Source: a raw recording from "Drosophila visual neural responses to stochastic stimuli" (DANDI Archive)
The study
The authors use two-photon microscopy to image neurons of the motion-detection circuit in the optic lobe of living flies viewing visual stimuli. They alter ion channel expression in single cell types to ask how the timing of excitatory and inhibitory inputs relates to the speed tuning of direction-selective T4 (light edges) and T5 (dark edges) cells.

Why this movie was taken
It is one of many recordings, not chosen for what it shows, and may be uneventful. By its label (T4T5_GC6f_Mi4) it is a genetic control: a female with the Mi4 driver and no manipulation. Mi4 is an inhibitory input to T4. T4 and T5 carry GCaMP6f, brighter when calcium rises. Left panel: fluorescence, fixed contrast. Right panel: dF/F against each pixel's 25th percentile in this clip, black -56.8% to white +500.7%; grey levels only. It covers 0 to 59.69 s in 195 frames, about 0.31 s apart (4 raw frames averaged, assuming 13 Hz), the first 780 of 12762 raw frames. Scale and stimulus times are not recorded. Frames appear already motion-corrected, so black margins and jumps can occur; 36 strongly shifted raw frames were moved back. Horizontal stripes or uniform flicker are probably stray stimulus light. Orientation may be rotated or mirrored.

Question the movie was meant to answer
Does calcium in T4 and T5 cells of a control fly change during a visual-stimulus session, and if so, where and when?

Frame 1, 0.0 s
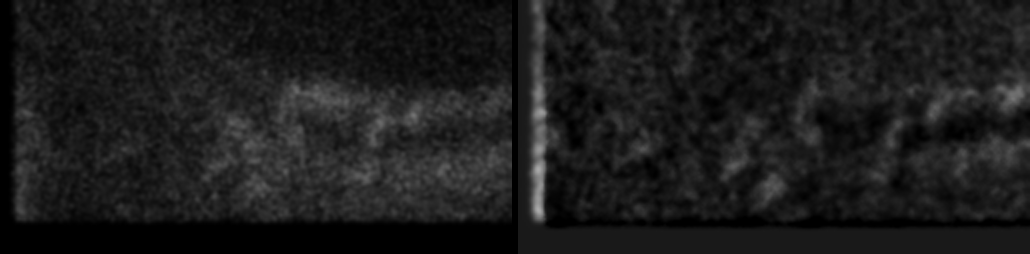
T4 and T5 cells compute local motion in the fly's optic lobe. T4 dendrites gather inputs about light edges in the medulla, T5 dendrites gather inputs about dark edges in the lobula, and both send axons to the lobula plate, where terminals are sorted into four layers by preferred direction. Earlier work shows that T4 gains its direction selectivity by combining fast central excitation, from cells such as Mi1 and Tm3, with offset inputs that include GABA-releasing Mi4. The relative timing of these inputs should help set which speeds drive the cell. This fly has the Mi4 driver but no channel manipulation, so Mi4 should be working normally and the recording gives a baseline.

GCaMP6f reports calcium entering T4/T5 neurites as they depolarize. At this moment the labelled neuropil shows dim, patchy fluorescence in two bands separated by a darker gap, probably neighbouring lobula plate layers, though the frame cannot confirm that or separate T4 from T5. A few patches along the upper band sit above their own low baseline, but they run beside equally sharp strips below baseline, as expected if the tissue lies slightly out of its usual place. This frame therefore shows no clear calcium response yet; the bright strip at the edge also comes from motion correction.

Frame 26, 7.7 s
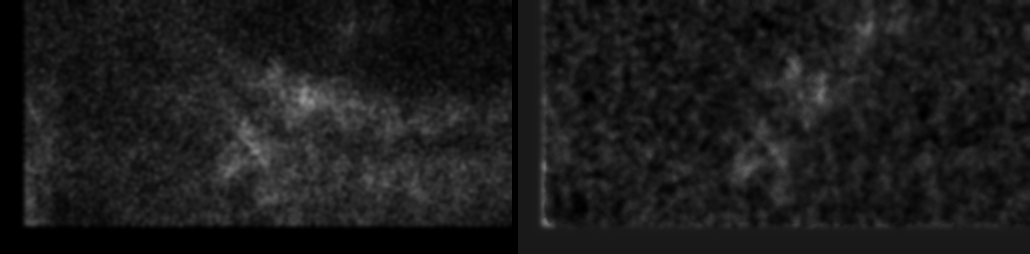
T4/T5 neurites show no sustained, tissue-wide calcium rise over these 7.7 s; the changes are local and brief. The oblique arm continuing from the upper band is most raised near 0.6 s, still raised at 1.5 s, and subsides over the next few seconds. A focal spot on the upper band then stays bright in raw fluorescence at 2.5 and 3.7 s but is barely above its own baseline, so it is probably a neurite that is simply bright at rest. From about 6.5 s, and clearest at 7.7 s, several small patches rise where the two bands converge, while the bands away from that junction stay near baseline.

Local calcium entry into a few neurites would fit, since each T4 or T5 cell samples a small part of visual space. However, one patch lies in normally dark tissue, so the brain may instead have shifted in depth. The brain also settles sideways in the first 0.6 s, which could exaggerate the arm's early rise. Background outside the labelled tissue stays flat, so the fly's screen is probably not changing in overall brightness.

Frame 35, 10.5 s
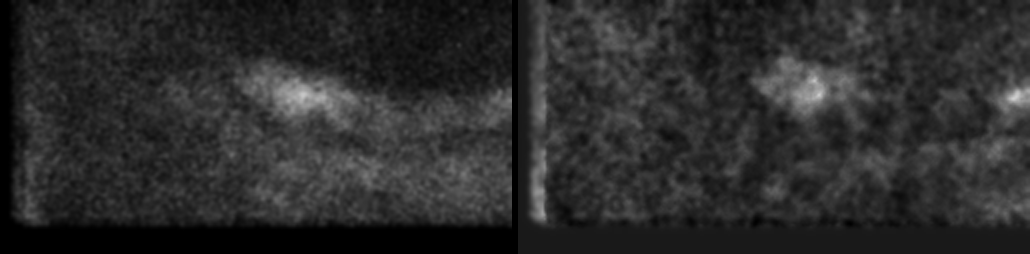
T4/T5 neurites in one stretch of the upper band brighten sharply by 10.5 s, the strongest candidate calcium response so far, just as the whole field begins to lighten. The spot I called bright at rest widens along the band and, with the background removed, nearly doubles between 9.8 and 10.5 s. A second, smaller patch rises farther along the same band. Neighbouring T4/T5 neurites are probably depolarizing together within about 0.7 s, which GCaMP6f is fast enough to report. Nearby terminals within a layer share a preferred direction and view adjacent parts of space, so a moving edge could recruit them together.

The screen is probably brightening too. From about 9.2 s the signal rises across the field, unlabelled tissue included, as stray stimulus light would. T4 cells respond to brightness increments and T5 cells to decrements (PMC5582866), so T4 is the likelier source, though that is a guess. Movement remains a partial rival: from 8.6 to 9.5 s the bands shift and show paired bright and dark edges, but a sideways shift would not readily double the spot's brightness. Of the patches near the junction at 7.7 s, the oblique one had faded by 8.0 s and the upper one by about 9 s.

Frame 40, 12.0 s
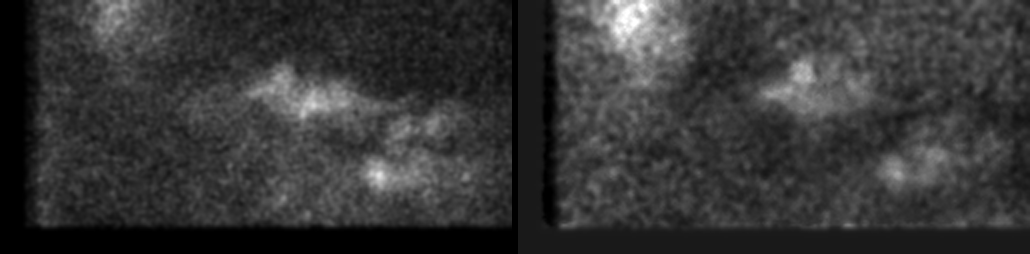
Separate groups of T4/T5 neurites now appear to be active one after another, which strengthens the case for calcium responses. The upper-band patch stays raised for more than a second, breaks up into small bright spots that could be axon terminals, and is weaker by 12.0 s. As it declines, a short row of puncta between the upper and lower bands stands out at 11.7 s, and by 12.0 s the lower-band end dominates. A third, larger patch in previously dim tissue, far from both, is faint at 11.7 s and strong at 12.0 s.

A moving edge reaching different receptive fields in turn, or driving layers with different preferred directions, could produce this staggered timing. The background in unlabelled tissue has climbed well above its level at the start, which suggests that the screen is becoming bright, so a light edge and T4 responses are the likeliest reading, still a guess. Stray light alone would lift the field evenly and cannot make these separate patches. One sideways shift would not easily explain them either, although a small change of depth could contribute to the third.

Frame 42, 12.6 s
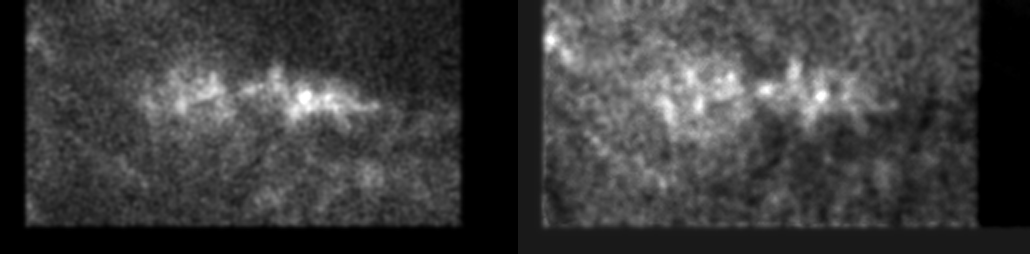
The active zone among T4/T5 neurites now travels from the previously dim tissue toward the two bands. The large patch spreads inward at 12.3 s, and by 12.6 s the activity lies in a cluster of sharp puncta beside the upper band, in line with it, while the place where it began has dimmed. With the background removed, these puncta reach about five times their resting brightness, more than a small focus change would readily give. The upper band's own puncta brighten again in the same places, and the bright end of the lower band fades.

An edge reaching neighbouring receptive fields in turn would hand activity on in this way. Because background light is still high, a light edge driving T4 fits best, though the stimulus itself is not recorded.

The black strip that opens along one side comes from frames whose large registration shift was moved back. The opposite margin and the upper-band landmarks stay nearly in place, so it does not show a jump of the brain. It does hide the outer ends of both bands, so their activity cannot be judged here. A slight change in depth cannot be excluded.

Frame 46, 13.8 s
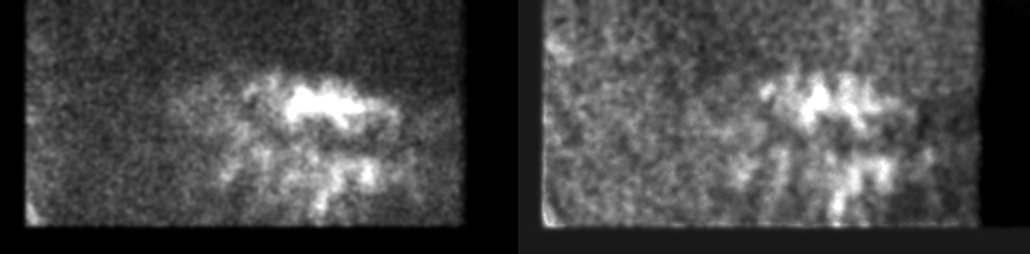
Neighbouring groups of T4/T5 neurites continue to brighten in sequence, carrying the active zone from beside the upper band into the lower band. The cluster beside the upper band weakens by 12.9 s as puncta rise along the oblique neuropil joining the two bands. The bright zone then travels into the lower band by 13.2 to 13.5 s and reaches farther along it by 13.8 s, weakening behind. Meanwhile the upper band dims slightly at 13.2 s, then rises strongly in place.

T4/T5 terminals are arranged retinotopically, so an edge crossing adjacent receptive fields could produce such a travelling zone; the upper band's separate rise might reflect another layer or part of the visual field. Background light reaches its highest level so far by about 13.8 s, so the screen has probably filled with light. That favours a light edge and T4, but it is an inference from stray light, not a stimulus record.

The black strip widens and narrows as shifted frames are moved back, while the upper band's puncta reappear in the same places, so the strip is not evidence of a tilting brain. It still hides the outer ends of the bands.

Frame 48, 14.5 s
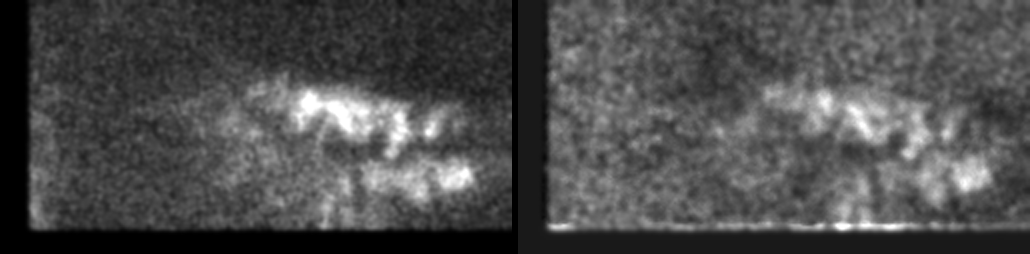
The active zone among T4/T5 neurites moves farther along both bands, in the same direction. In the lower band, one focal patch stands out at 14.2 s; by 14.5 s it has faded and the outermost stretch, only faintly raised just before, is strong. The upper band's main patch weakens only modestly while new puncta rise beyond its end, and the oblique neuropil behind dims. Calcium rising ahead and decaying behind would fit an edge crossing neighbouring receptive fields.

The parallel advance is a complication, though. In other work, different lobula plate layers prefer different, often opposite, directions, so one edge should not drive two layers equally. The bands may belong to the same map, or the second layer may be responding to a direction it does not prefer.

The black strip closes at 14.5 s because the moved-back frames end, not because tissue moved outward. Landmarks shift slightly, which may sharpen some edges, but the outer lower-band tissue was already in view and dim at 13.8 s, so a sideways shift of the field edge alone did not reveal it.

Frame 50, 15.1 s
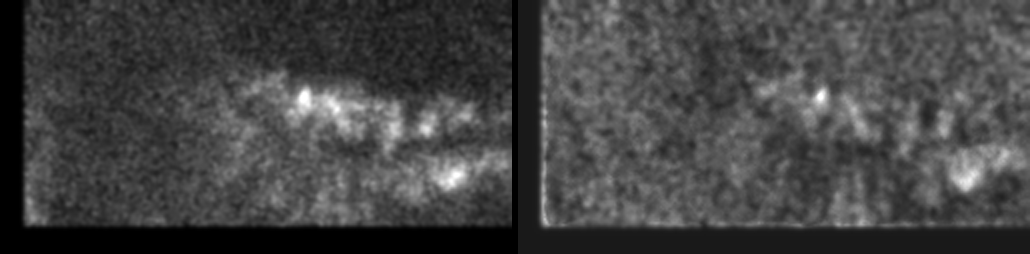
Calcium in the T4/T5 neurites appears to be decaying along most of the upper band, while the active zone reaches the outermost lower band. The outer lower-band patch peaks at 14.8 s without moving, as neurites beyond it brighten out to the field edge; by 15.1 s the patch is weaker but those neurites remain raised. A punctum near the upper band's outer end also peaks at 14.8 s and then fades, whereas the tissue behind declines throughout.

The field margin hardly moves between 14.5 and 14.8 s, so this rise strengthens the calcium reading over sideways drift, though not over a depth change. Fading within about 0.3 to 0.6 s fits GCaMP6f after calcium entry falls, probably as an edge leaves those receptive fields.

The compact upper-band spot that stands out at 15.1 s is less convincing: it shifts slightly with the margin, and dark gaps appear between puncta, so displacement probably contributes.

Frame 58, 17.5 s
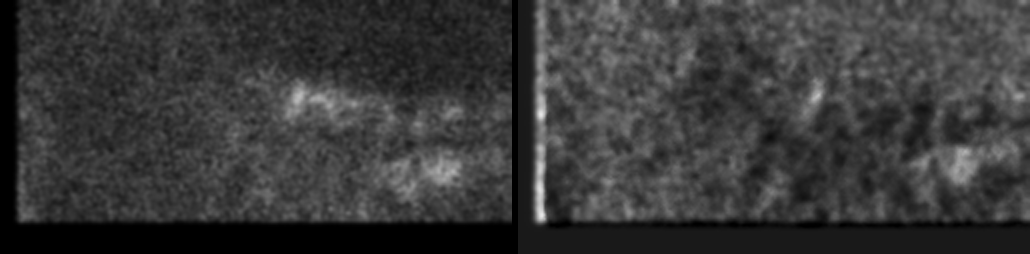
Calcium in most active T4/T5 neurites is probably returning toward rest, and the travelling zone recruits no new tissue. The upper band's outer puncta weaken by 15.4 s and have mostly faded by 16.3 s, while its inner end declines more slowly. The compact spot there fades in place from 15.4 to 16.3 s, so real calcium decay may explain more of it than I allowed at 15.1 s. Its streaked form at 16.6 and 17.5 s coincides with margin jumps and is probably displacement.

The outer lower-band patch behaves differently: it stays strong to about 16 s, drops by 16.3 s, then partly recovers by 17.2 s. The margin is similar at 16.3 and 17.2 s, so sideways drift alone does not explain that recovery. Renewed or continuing input to those neurites would, but so could a depth change.

The background holds at a high, steady level, as if the screen stays bright after the edge has passed. Added stray light lifts dF/F most in dim tissue, so the bands and the gap between them look dark by comparison although they remain above baseline. That contrast shows neither loss of focus nor inhibition.

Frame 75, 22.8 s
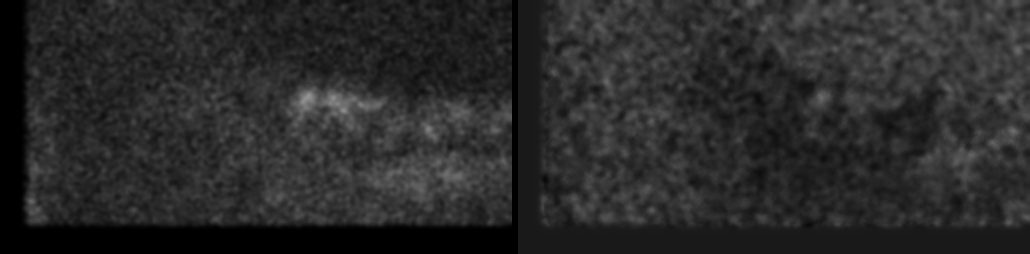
T4/T5 neurites settle into a quiet period, with no new travelling zone for about 5 s. The outer lower-band patch, the last strong signal, has mostly faded by 18.5 s. It brightens weakly at about 19.7 to 20.3 s and falls again by 20.9 s, too small and brief a change to call a second response. The upper band's inner end stays visible in fluorescence at roughly the level it had before the wave, which supports my early reading that these neurites are simply bright at rest, through dense labelling or steady resting calcium.

The streak at that inner end strengthens and weakens with the field margin, almost vanishing at 20.9 s and returning at 21.8 s, so displacement explains it best.

Background light stays high until about 21.8 s and then begins to fall. The screen was therefore probably bright but unchanging for most of this quiet period. In other work T4 and T5 hardly respond to full-field changes in light (PMC13211874), so silence without a moving edge is what a healthy motion detector should give.

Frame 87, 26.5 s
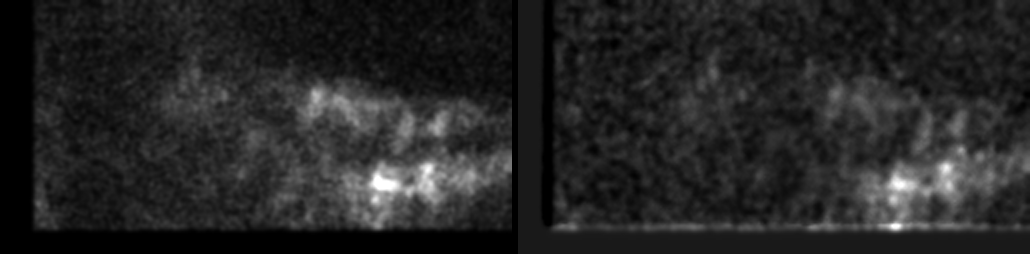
T4/T5 neurites produce a second travelling wave of activity, ending the quiet period. Previously dim neuropil away from the bands brightens first, at 24.3 s. By 25.2 s the active zone lies in puncta nearer the bands, and by 25.8 s it reaches the inner approach to the lower band, as the upper band's inner end rises in place. At 26.5 s that approach has faded and the lower band is strong, while the upper band's inner end weakens and puncta farther out rise.

The field margin shifts between 24.0 and 24.9 s, which may explain a brief rise at the outer ends of the bands, but then holds nearly still as the zone advances, so sideways drift cannot explain it. The first wave followed the same path into the lower band about 12 s earlier, which favours calcium evoked by a repeated stimulus, probably an edge crossing neighbouring receptive fields.

The background light changes the opposite way this time, falling back to its low starting level by 26.5 s. A dark edge would darken the screen and should drive T5 rather than T4 (PMC5582866). This wave may therefore be T5 activity along a path that T4 took in the first, although the neurites look alike here.

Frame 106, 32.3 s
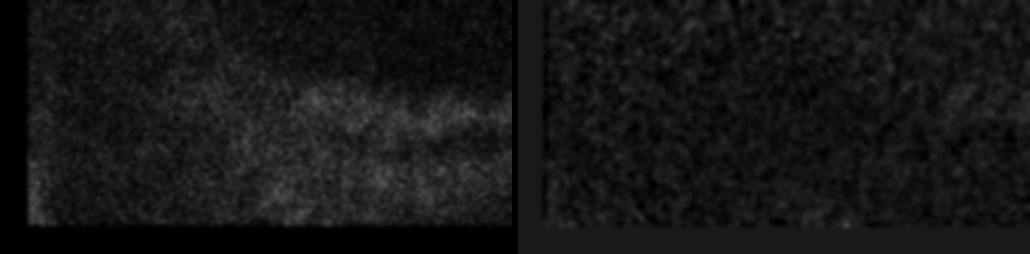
Most T4/T5 neurites drop back toward rest as the second wave ends, but a separate group activates late. The lower band loses nearly all its rise between 26.5 and 27.4 s, leaving only a few weak outer puncta by 28.3 s. GCaMP6f can decay this fast, and both bands stay recognisable in raw fluorescence, so calcium clearance explains the drop better than tissue leaving the focal plane.

Meanwhile the neuropil well away from the bands, only faintly raised at 26.5 s, brightens at 27.4 s, peaks near 28.3 s and is gone by 29.5 s, when a smaller patch farther out at the field edge is strongest. That patch fades by 30.5 s, and everything lies near baseline by 31.4 s. This second path runs away from the bands, so an edge may be crossing another part of the retinotopic map, or a different neuropil holding the dendrites. That is a guess. The margin shifts only slightly, though a depth change could still contribute.

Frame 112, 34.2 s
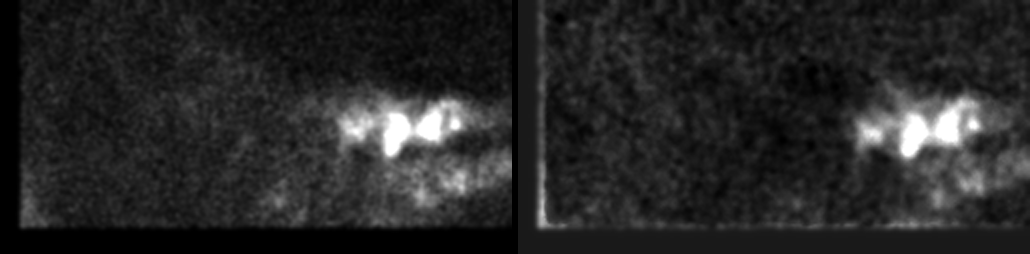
T4/T5 neurites produce a third wave of activity, travelling the opposite way and giving the strongest peak in the upper band so far. Both bands lie near baseline until 33.2 s, when the upper band's outer end rises faintly. By 33.5 s the outer stretches of both bands are active, and the zone then runs inward, with the outermost upper-band neurites dimming behind it by 34.2 s. The field margin moves only a small fraction of that distance, and both bands were already in view, so calcium explains this far better than drift.

An edge crossing the same receptive fields in the reverse direction would fit. Background light starts to climb again with the wave, which suggests a light edge and so T4, as in the first wave. The upper band now dominates while the lower band weakens by 34.2 s, whereas the lower band was stronger at 26.5 s. That swap suggests layers with opposing direction preferences, which eases the objection I raised at 14.5 s: both may respond, but unequally. The change from dark to light edge could also contribute, and without stimulus records this remains a guess.

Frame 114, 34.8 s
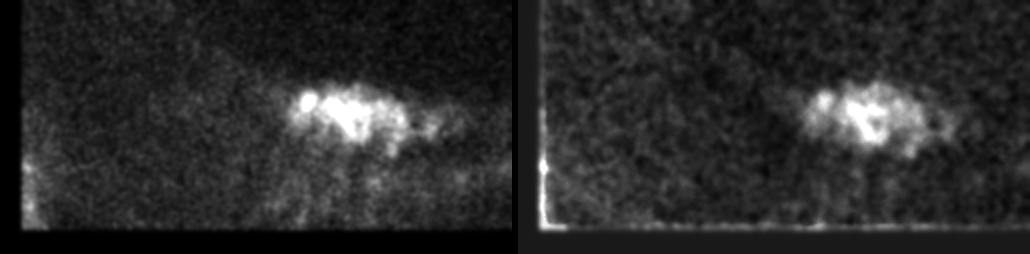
T4/T5 neurites of the upper band carry the third wave farther inward, each group brightening and then dimming in place. The outer patches that dominated at 34.2 s shrink by 34.5 s and are weak by 34.8 s, while the next stretch inward goes from modest to strong. The innermost punctum is faint at 34.5 s and bright at 34.8 s. Landmarks such as the tip hanging below the middle of the band keep their position as they fade, and the field margin moves only slightly, so calcium rising and clearing in successive neurites explains this better than drifting tissue.

The lower band loses about two thirds of its rise by 34.8 s, but a much weaker zone does pass inward along it, with its middle stretch raised at 34.5 s. Both bands are therefore driven, the upper far more strongly. That strengthens the idea that they belong to layers with different direction preferences, with an edge now moving close to the upper band's preferred direction. The stimulus remains a guess, and T4 cannot be told from T5 by the images alone.

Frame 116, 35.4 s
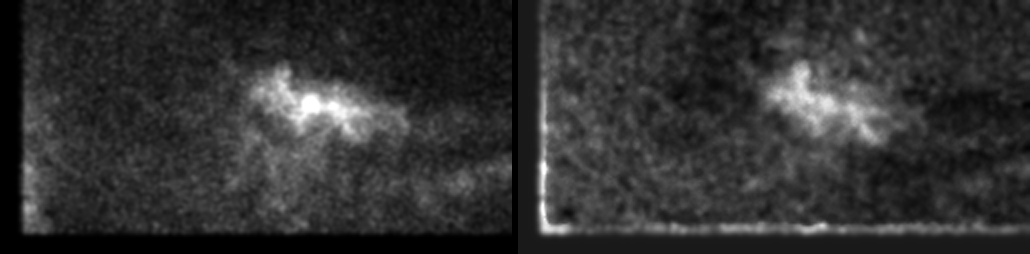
The third wave reaches the inner end of the upper band and weakens there. By 35.1 s the T4/T5 neurites inward of the bright punctum have joined in, including a small prong that is faint at first and among the most raised tissue by 35.4 s. The inner front barely advances after 35.1 s, while the oblique streak behind it dims in place and the hanging tip farther out disappears. Calcium is probably clearing there as an edge leaves those receptive fields. The front may stall because few labelled neurites continue in this plane, or because the edge slows or ends; the frames cannot tell.

The punctum is still the brightest spot in raw fluorescence but no longer stands out in dF/F, consistent with high resting signal. The field margin hardly moves, so sideways drift explains little. However, the outer band dips below baseline and fine detail softens by 35.4 s, so a slight focus change may exaggerate the decline; the dip alone does not show inhibition.

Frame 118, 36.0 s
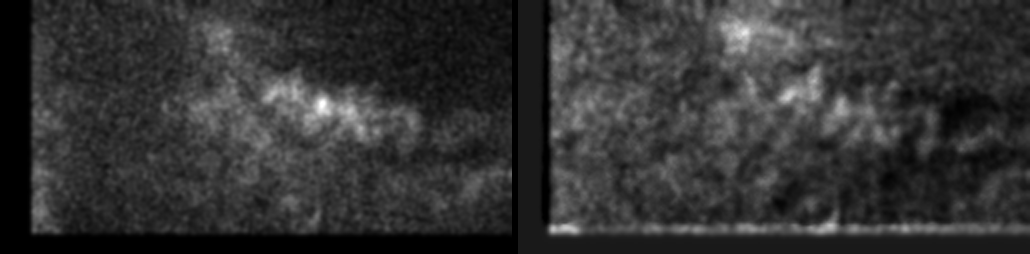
Activity in the T4/T5 neurites of the inner upper band keeps falling as the third wave ends there, while neuropil beyond that end becomes active. The punctum and the inner prong weaken in raw fluorescence at each step. Over the same time, tissue that was near baseline at 35.4 s rises as a broad, faint zone at 35.7 s, then narrows by 36.0 s to a compact patch at its far side.

This looks like the inward wave continuing past a stretch with few labelled neurites, so the stall at 35.4 s was probably only a pause. A second arm of the wave runs below: the oblique neuropil joining the two bands is most raised at 35.7 s, and the tissue beside the upper band follows at 36.0 s. That is the route of the first and second waves in reverse, as expected if an edge recrossed the same receptive fields.

Movement contributes too: the band shifts with the field margin, and its dF/F breaks into fragments beside dark gaps. The new patch does not follow that shift, which argues against simple sideways drift. Some of the faint, even rise around it is probably stray light, because the background climbs everywhere.

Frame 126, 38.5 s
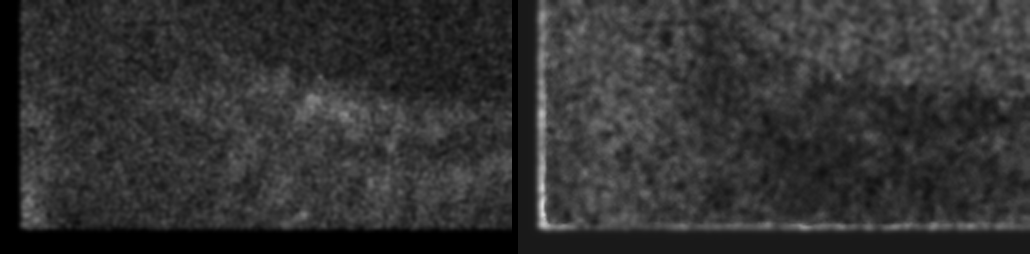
The third wave leaves the imaged T4/T5 neuropil, and the upper band's inner end returns to rest. The compact patch beyond that end has gone by 36.3 s, when a new spot is active farther out at the field edge; by 36.9 s that has gone too. This onward step supports a continuing inward wave. It leads toward the side where the second wave began, as expected if an edge recrossed the same receptive fields in reverse, though that remains a guess.

The inner upper-band neurites fade in place over about 1.2 s, from 36.3 to 37.5 s, slower than the 0.3 to 0.6 s declines seen in the outer neurites. Lingering calcium or weak continuing input could explain this.

After 37.5 s the background light keeps rising, lifting unlabelled tissue most in dF/F because it starts dimmest. The bands only look dark beside it: they too remain above their own baseline. Their fine detail is harder to see because the added light brings noise. So the screen has probably become bright behind a light edge, and this contrast shows neither inhibition nor a clear change of depth.

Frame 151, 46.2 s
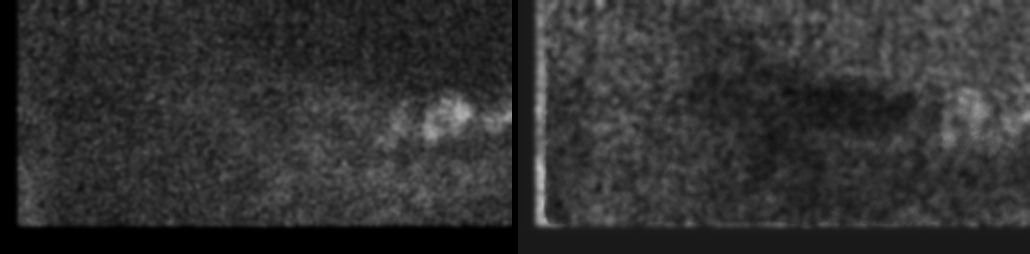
T4/T5 neurites of the outer upper band brighten abruptly by 46.2 s, after a long stretch without a travelling wave. Their patch is only slightly raised at 44.9 s, a little clearer at 45.8 s, then becomes strong puncta with a second bright spot farther out. The third wave also began at this outer end, so this may be the start of another inward wave, but one frame cannot show direction.

Before that, the screen was probably bright and steady: background light holds a plateau from about 39.5 to 45 s. It washes out the bands and adds noise, so the inner end's punctum is hard to see by 40.9 s as its signal settles to rest. Once that light is allowed for, the band pattern keeps its shape and position from before the third wave, so the focal plane has not been lost. T4/T5 quiet under unchanging light is expected of motion detectors. Very weak signals could still be hidden by the noise.

The bands carry slightly less signal than before the third wave. Lower resting calcium under the bright screen is possible, but a small depth change would look the same. The strong, local rise at 46.2 s needs calcium entry.

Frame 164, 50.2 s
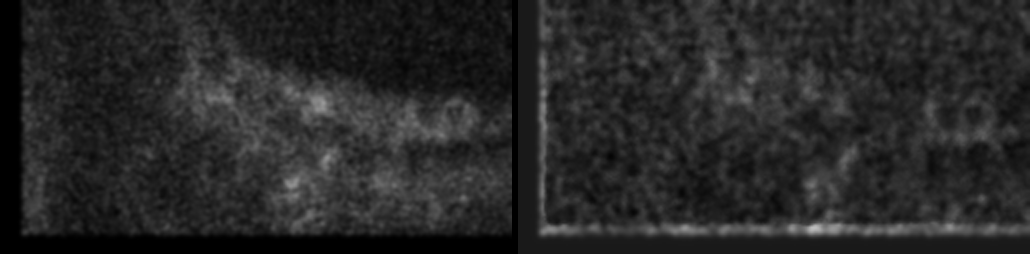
T4/T5 neurites carry a fourth wave inward along the upper band, so the brightening at 46.2 s was its start. The active zone reaches the middle of the band by 46.8 s and its inner end by 47.4 s, dimming behind. At 48.0 s it appears in the oblique arm beyond, then weakens by 48.9 s and has nearly gone by 49.5 s. The lower band shows only weak puncta. The direction, similar pace and upper-band dominance repeat the third wave, which favours calcium evoked by a recurring edge near that layer's preferred direction. The upper-band signal is less than half as strong, though. Background light falls from about 47 s, so a dark edge is probably darkening the screen, and T5 may carry this wave where T4 carried the third.

The arm's very high dF/F is less certain. The field margin shifts at 48.0 s, and labelled tissue moving into a usually dim spot would exaggerate a real rise. From 48.9 s both bands and their gap look sharper, at least partly because stray light and its noise are fading. Small puncta at the inner lower band near 49.8 to 50.2 s rise above that, from local calcium or slight displacement.

